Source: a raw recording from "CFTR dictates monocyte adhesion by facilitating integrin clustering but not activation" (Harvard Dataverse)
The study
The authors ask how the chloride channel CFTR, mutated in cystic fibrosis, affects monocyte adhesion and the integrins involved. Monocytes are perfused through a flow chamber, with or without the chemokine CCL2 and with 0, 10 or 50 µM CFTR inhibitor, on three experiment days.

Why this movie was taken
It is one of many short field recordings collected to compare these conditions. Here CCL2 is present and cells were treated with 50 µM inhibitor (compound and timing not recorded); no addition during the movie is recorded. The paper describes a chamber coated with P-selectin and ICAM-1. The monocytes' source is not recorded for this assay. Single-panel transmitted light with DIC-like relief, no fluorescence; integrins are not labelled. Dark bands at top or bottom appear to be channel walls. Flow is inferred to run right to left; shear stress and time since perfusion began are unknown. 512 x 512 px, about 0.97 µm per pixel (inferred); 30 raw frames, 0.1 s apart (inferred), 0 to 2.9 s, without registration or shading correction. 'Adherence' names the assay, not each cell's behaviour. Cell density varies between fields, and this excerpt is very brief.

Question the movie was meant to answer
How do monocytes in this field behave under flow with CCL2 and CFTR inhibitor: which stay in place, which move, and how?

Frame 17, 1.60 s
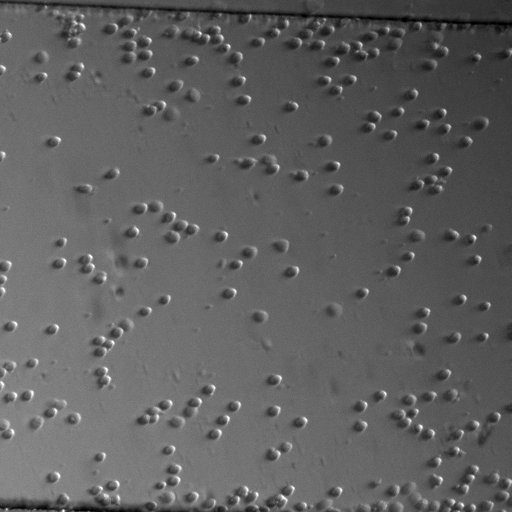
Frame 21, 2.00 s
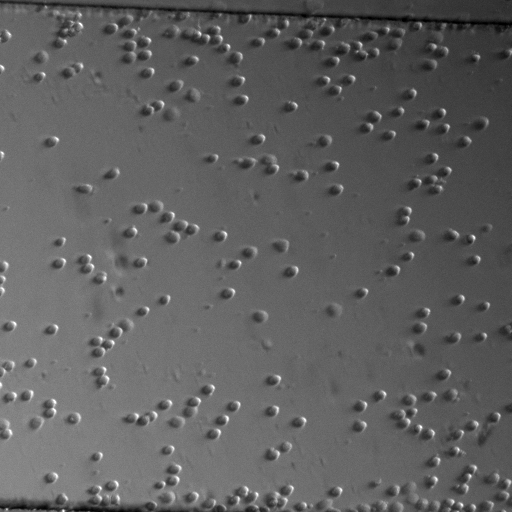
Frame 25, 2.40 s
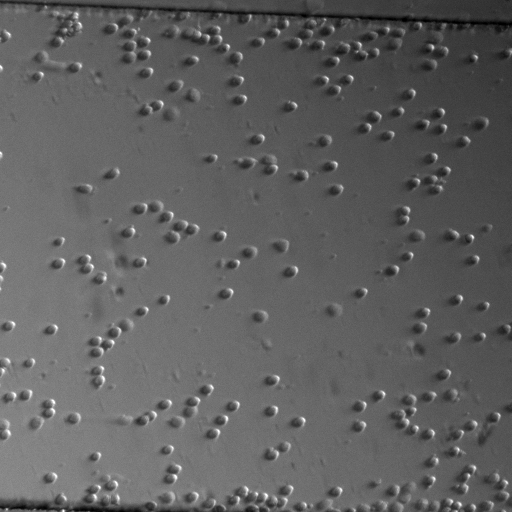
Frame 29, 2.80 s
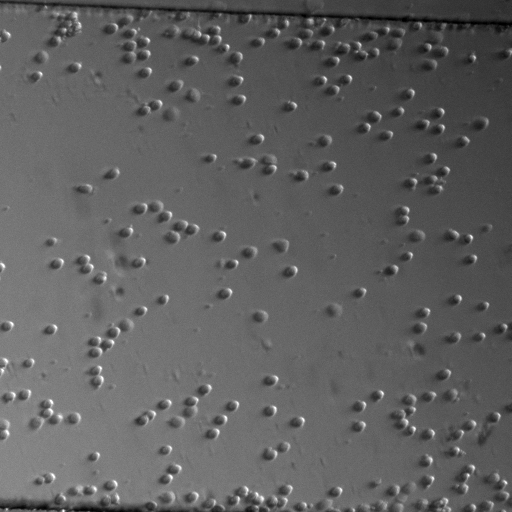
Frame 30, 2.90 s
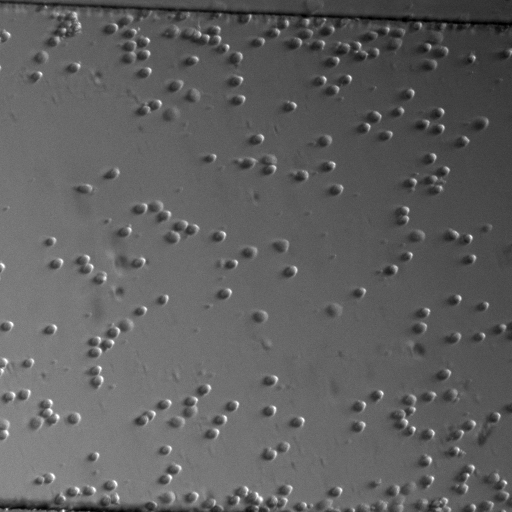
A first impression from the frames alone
A freed monocyte crosses a broad held cell and is caught immediately on its downstream side. At 2.40 s the streak points straight at the broad cell. At 2.50 s a sharp cell sits just downstream, touching or nearly so, then creeps away within 0.3 s. Stopping there after about 60 µm suggests capture in the slow wake of the obstacle, or brief tethering to the broad cell's membrane. The other two captures from flow also end beside a cell. Whether it went over or around was not resolved.

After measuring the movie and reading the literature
Freed monocyte is re-caught behind another cell
A white blood cell torn loose by flow shot about 63 µm downstream, met another cell that was holding on, and within about 0.2 s was touching the downstream side of that cell and rolling slowly again, which resembles the known process of cell-on-cell 'secondary capture'.

What is untested comes first. No adhesion molecule was blocked, no inert obstacle was used, and the number of cells passing held cells uncaught could not be measured, because my streak count did no better than its control. The event is seen; its cause is inferred.

The event is real. A monocyte rolls over its neighbours in the lower-middle cluster during about frames 15-24, then comes loose. In frame 25 it is a blurred remnant with a faint streak aimed at a broad held cell. In frame 26 a sharp cell sits 11.7 px behind that cell's centre, touching it, 64.8 px (about 63 µm) from its last position. It rolls on at about 23 µm/s, against 16 µm/s before release, into the next group, so it was slowed rather than arrested. The held cell does not move. Projection or averaging played no part; only the crossing falls between exposures.

The first reader could not say whether it went over or around. Streak signal is strongest at the broad cell's upstream rim (-4.0, SD 0.34), weaker over its body (-1.8, SD 0.50) and absent just downstream. No comparable streak passes above or below. So it met the obstacle on its centre line and probably crossed over it.

Is landing behind a cell more than chance? For this event alone, no: 33% of free positions on its rows qualify, and it also lies in front of another held cell. Across six movies, four of five clean captures from flow lie behind a held cell. Leaving out the nominated event it is three of four, P about 0.001, or 0.0002-0.027 with other zone sizes. But all three come from one sister field, so the pattern is suggestive. One cell in the 10 µM field was caught in open space, and a caught pair in the sister field was lost again after about 0.3 s. Three movies gave no clean captures, so nothing is shown about CCL2 or CFTR.

The best explanation is secondary capture, about 0.65 likely. Flowing neutrophils tether to neutrophils rolling on P-selectin and transfer to the surface through L-selectin and PSGL-1 (PMC5437312). Tumour cells are caught downstream of adherent neutrophils, attributed to reduced shear and drag (PMC3281875). The movie cannot separate a membrane bond from hydrodynamic shelter.

The dataset record does not mention this; the paper's text was unavailable. What remains is one well-caught monocyte example of a known process, of modest interest. Blocking L-selectin, inert obstacles and 1 kHz filming would decide the mechanism.

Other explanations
The first two overlap with the best explanation and with each other.
1) Hydrodynamic shelter plus ordinary re-tethering to the coated surface: about 0.35 as the main ingredient. For: lower drag beside a held cell is modelled (PMC3281875). Against exclusivity: signal build-up at the rim and over the cell suggests contact. Not testable here.
2) Transient membrane bond (L-selectin/PSGL-1 type): about 0.35 as the main ingredient. For: known for neutrophils on P-selectin (PMC5437312). Against: no tether resolved, no label, held cell not displaced.
3) Chance landing: about 0.25 for this event (null 12% at random positions, 33% on its own rows). For: one cell re-caught in open space after about 67 px. Against: centre-line contact signal and 3 of 4 other events, though from one field.
4) Tether to the upstream cluster reaching full stretch: about 0.05. 63 µm exceeds the 2-30 µm tethers of PMC4928115, and the cell keeps rolling.
5) Identity error (the caught cell is a different one): about 0.05. Streak line, timing and one-for-one disappearance match.

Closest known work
Nearest: PMC5437312 (passages opened). It states that flowing neutrophils use L-selectin-PSGL-1 to tether to and roll on neutrophils already rolling on immobilised P- or E-selectin, then transfer to the chamber surface; anti-L-selectin blocks it. Same: sequence and P-selectin chamber. Differs: neutrophils, molecular block, no single-cell landing position in the passages read.
PMC3281875 (passages opened): moving tumour cells tend to be captured by an adherent neutrophil on its downstream side, not upstream or lateral sides; models reduced shear and drag. Same: geometry and proposed physics. Differs: tumour cell on neutrophil.
PMC8230032 (passages opened) cites Walcheck 1996, neutrophil-neutrophil L-selectin/PSGL-1 interactions that amplify accumulation on P-selectin in vitro. PMC5437312 cites Kunkel 1998 and Eriksson 2001 on secondary capture in vivo. Those originals were not opened; one recalled id was unavailable.
PMC4928115 (passages opened): tether break gives a micro-jump during rolling; no re-capture behind another cell in the passages read.
Left as new: only a time-resolved single case in monocytes under CCL2 with CFTR inhibitor.

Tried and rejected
Automatic appearance detection with a cell template gave about 70 candidates, most of them detector flicker in clusters, wall cells or local swings of touching cells. Main frame 28 (78,489) is a local hop of a neighbouring cell; main frames 16 and 18 are short shifts beside clusters. The apparent nudge of the broad cell was rejected as template overlap. Side-passage streaks were looked for and not found. The streak count meant to give the number of uncaught passes failed its control: streaks against flipped control were main 11/11, CCL2 50 field 2 20/17, field 7 2/6, NA 27/34, NA 50 2/0, CCL2 10 7/1. Streaks spanning up to about 290 px in CCL2 50 field 2 (frames 8, 13, 26) suggest that cells also travel far uncaught. The first reader's two other captures were not specified; no further clean capture from flow was found in the main movie. PMC507526 was unavailable.

